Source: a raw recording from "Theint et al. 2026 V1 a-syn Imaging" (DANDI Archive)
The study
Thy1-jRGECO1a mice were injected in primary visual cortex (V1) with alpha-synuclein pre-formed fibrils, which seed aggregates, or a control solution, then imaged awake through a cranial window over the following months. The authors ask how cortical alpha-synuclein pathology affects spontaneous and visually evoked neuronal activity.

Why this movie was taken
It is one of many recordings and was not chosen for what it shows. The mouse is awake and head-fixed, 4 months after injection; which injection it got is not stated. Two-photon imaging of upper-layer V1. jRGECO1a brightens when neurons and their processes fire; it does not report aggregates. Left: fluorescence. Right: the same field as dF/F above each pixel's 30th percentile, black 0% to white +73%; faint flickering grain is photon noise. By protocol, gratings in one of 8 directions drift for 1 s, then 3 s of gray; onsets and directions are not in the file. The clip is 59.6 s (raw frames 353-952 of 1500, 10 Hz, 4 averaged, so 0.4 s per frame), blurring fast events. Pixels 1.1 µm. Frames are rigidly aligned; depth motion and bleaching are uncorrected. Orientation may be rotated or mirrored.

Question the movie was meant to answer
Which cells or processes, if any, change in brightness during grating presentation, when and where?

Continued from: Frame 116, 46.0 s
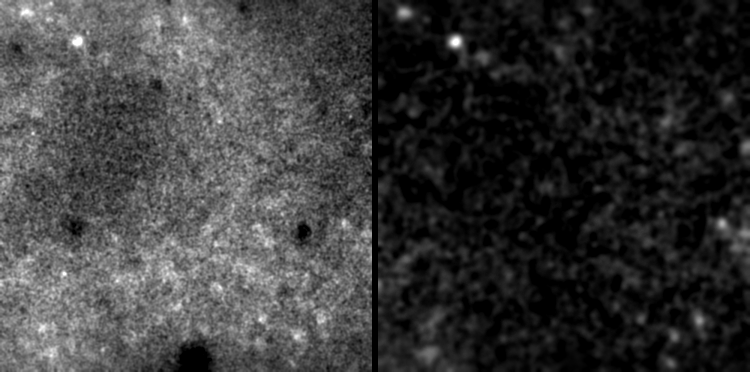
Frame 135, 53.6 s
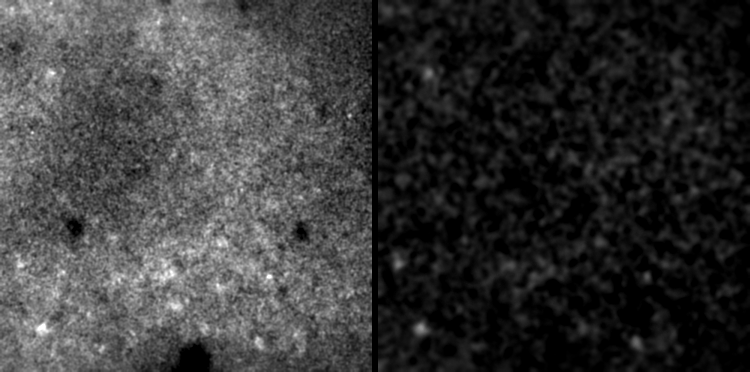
The network passes through near-silence and further lifts, each with few strong bursts. The far-side profile that flared at 46.0 s loses well over half its signal at each step and is nearly gone by 47.2 s, close to calcium clearance. One soma or thick dendrite beside the small vessel on the large-vessel side stands out from 46.4 to 47.2 s as the neuropil sinks below baseline almost everywhere, and is lost by 48.4 s. It also fired nearly alone at 14.4 s, 32 s before, so a delayed, direction-dependent response is possible.

Neuropil then rises first on the far side at 48.4 s, with two profiles there, and evenly across the field at 48.8 s; almost none of its profiles are strong, as at 16.8 s. The rise has gone by 49.6 s, and after a deep dip at 50.0 s a separate lift appears at 50.4 s, outside the 4 s rhythm. Another builds through 52.4 s to an even peak at 52.8 s, when the profile just beside the large vessel and one between the vessels fire. By 53.6 s the neuropil has fallen and the isolated far-side profile is among the few still visible.

Peaks at 48.8 and 52.8 s fit the 4 s recurrence, supporting grating drive; the 50.4 s lift is probably spontaneous or arousal-related.

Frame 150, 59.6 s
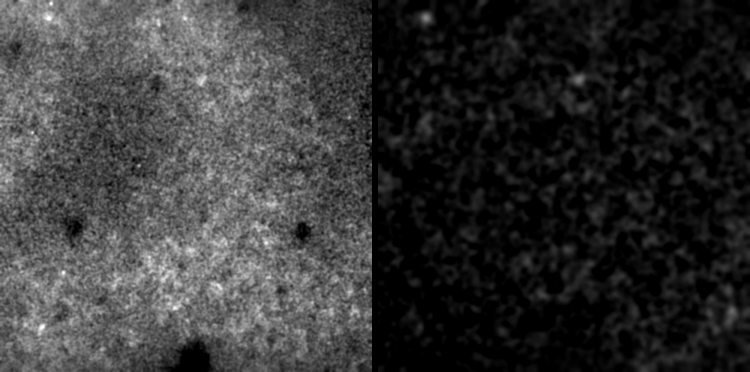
The network makes a last rhythmic lift, then passes activity to other somata or thick dendrites and quietens. From a trough at 54.8 s, neuropil climbs to a peak at 56.8 s. Two profiles, one toward the edge and one between the vessels, fire at 56.4 s, and at 56.8 s the profile to the side of the large vessel flares with its neighbour. By 57.6 s the neuropil and the strongest profile are lost, but the neighbour lingers and the one just beside the vessel, active since 56.4 s, stays at least as bright. Outlasting the falling surroundings favours local firing.

These three also fired together at 24.8-25.6 s, 32 s earlier. At 58.0-58.4 s they have fallen silent while a weaker off-rhythm rise lights scattered far-side profiles, and after a dip at 58.8 s only two stand out clearly at 59.6 s.

Across the clip, the pattern of profiles in each lift resembles the one 32 s before it more than any other lift, and the lifts keep to a 4 s rhythm. Gratings shown in a repeating order of eight directions therefore probably drive them, and several profiles are probably direction-tuned. Which direction each prefers cannot be read without the onsets, and nothing here reports alpha-synuclein.

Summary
Cortical pyramidal neurons spike when excitatory input outweighs inhibition. Each spike admits calcium, which brightens jRGECO1a; in mouse V1 the signal halves in about 0.39 s after a grating ends [PMC4846379]. Here a dim mesh of dendrites and axons carried shared activity, while a few somata or thick dendrites fired strongly in turn.

After early lifts at 2.4, 4.8 and 6.4 s, shared neuropil lifts peaked near 8.8, 12.4, 16.8, 20.8, 24.8, 28.8, 32.8, 36.8, 40.8, 45.2, 48.8, 52.8 and 56.8 s. Others fell outside this rhythm, at 11.2, 30.0-30.8, 35.2 and 50.4 s. On average the lifts raised fluorescence by about 10% and faded at the pace of calcium clearance; some were followed by even undershoots, as at 18.0, 26.0, 34.0 and 42.4 s. Around 30.0-31.6 s a row of processes at the tissue edge fired between rhythmic lifts. The clip ended quietly at 59.6 s.

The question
Brightness changes in the neuropil across the whole field and in scattered profiles. The neuropil follows a 4.0 s rhythm that explains about a quarter of its variance and begins by 4.8 s. A black-screen recording from the same mouse a month later has no such rhythm, so grating drive is probable. The isolated far-side profile (8.8, 12.8, 20.8, 28.8, 41.2, 45.2, 53.2 s), the one just beside the large vessel (12.8, 25.2, 40.8, 45.6, 52.8, 57.2 s) and one between the vessels repeatedly join the lifts. Two beside the large vessel respond at some lifts and return 32 s later (12.4 and 45.2 s; 24.8 and 56.8 s), as direction tuning predicts if eight directions repeat in order. Other profiles fire between lifts, such as the far-side one at 19.2, 38.4 and 46.0 s, which looks spontaneous. Onsets and directions are inferred, so preferred directions and latencies remain unknown. Arousal or stimulus-linked movement may add to the lifts. Nothing here bears on alpha-synuclein.

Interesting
1. The set of active profiles in each lift resembles the set 32 s, or eight stimuli, earlier (correlation about 0.3, against no more than about 0.06 at any other spacing). Three other grating recordings, one from this mouse, show the same 32 s return, while the black-screen one does not. A fixed direction sequence acting on tuned cells is the best explanation, with high confidence. The stimulus log would confirm it and give tuning curves.

2. Aligned spots at the edge lit together at 30.0 s, flickered, then dimmed in place as neuropil rose. They could be one dendrite crossing the plane or a local group of cells. Joint activity is fairly certain, its source is not. A z-stack and correlations across all 1500 raw frames would separate these.

3. Neuropil and compact profiles partly dissociate: neuropil lifted with few strong profiles at 16.8 and 48.8 s, whereas single profiles fired in troughs at 14.4, 43.2 and 46.4 s. Either those gratings suited few cells in this plane, or shared input stayed below local spiking threshold. The lone profile at 14.4 s fired again at 46.4 s, so it may be a delayed, tuned response; only two events support this. Averaging by direction over the full recording, with pupil and running records and a calcium-insensitive marker to measure movement, would test it.

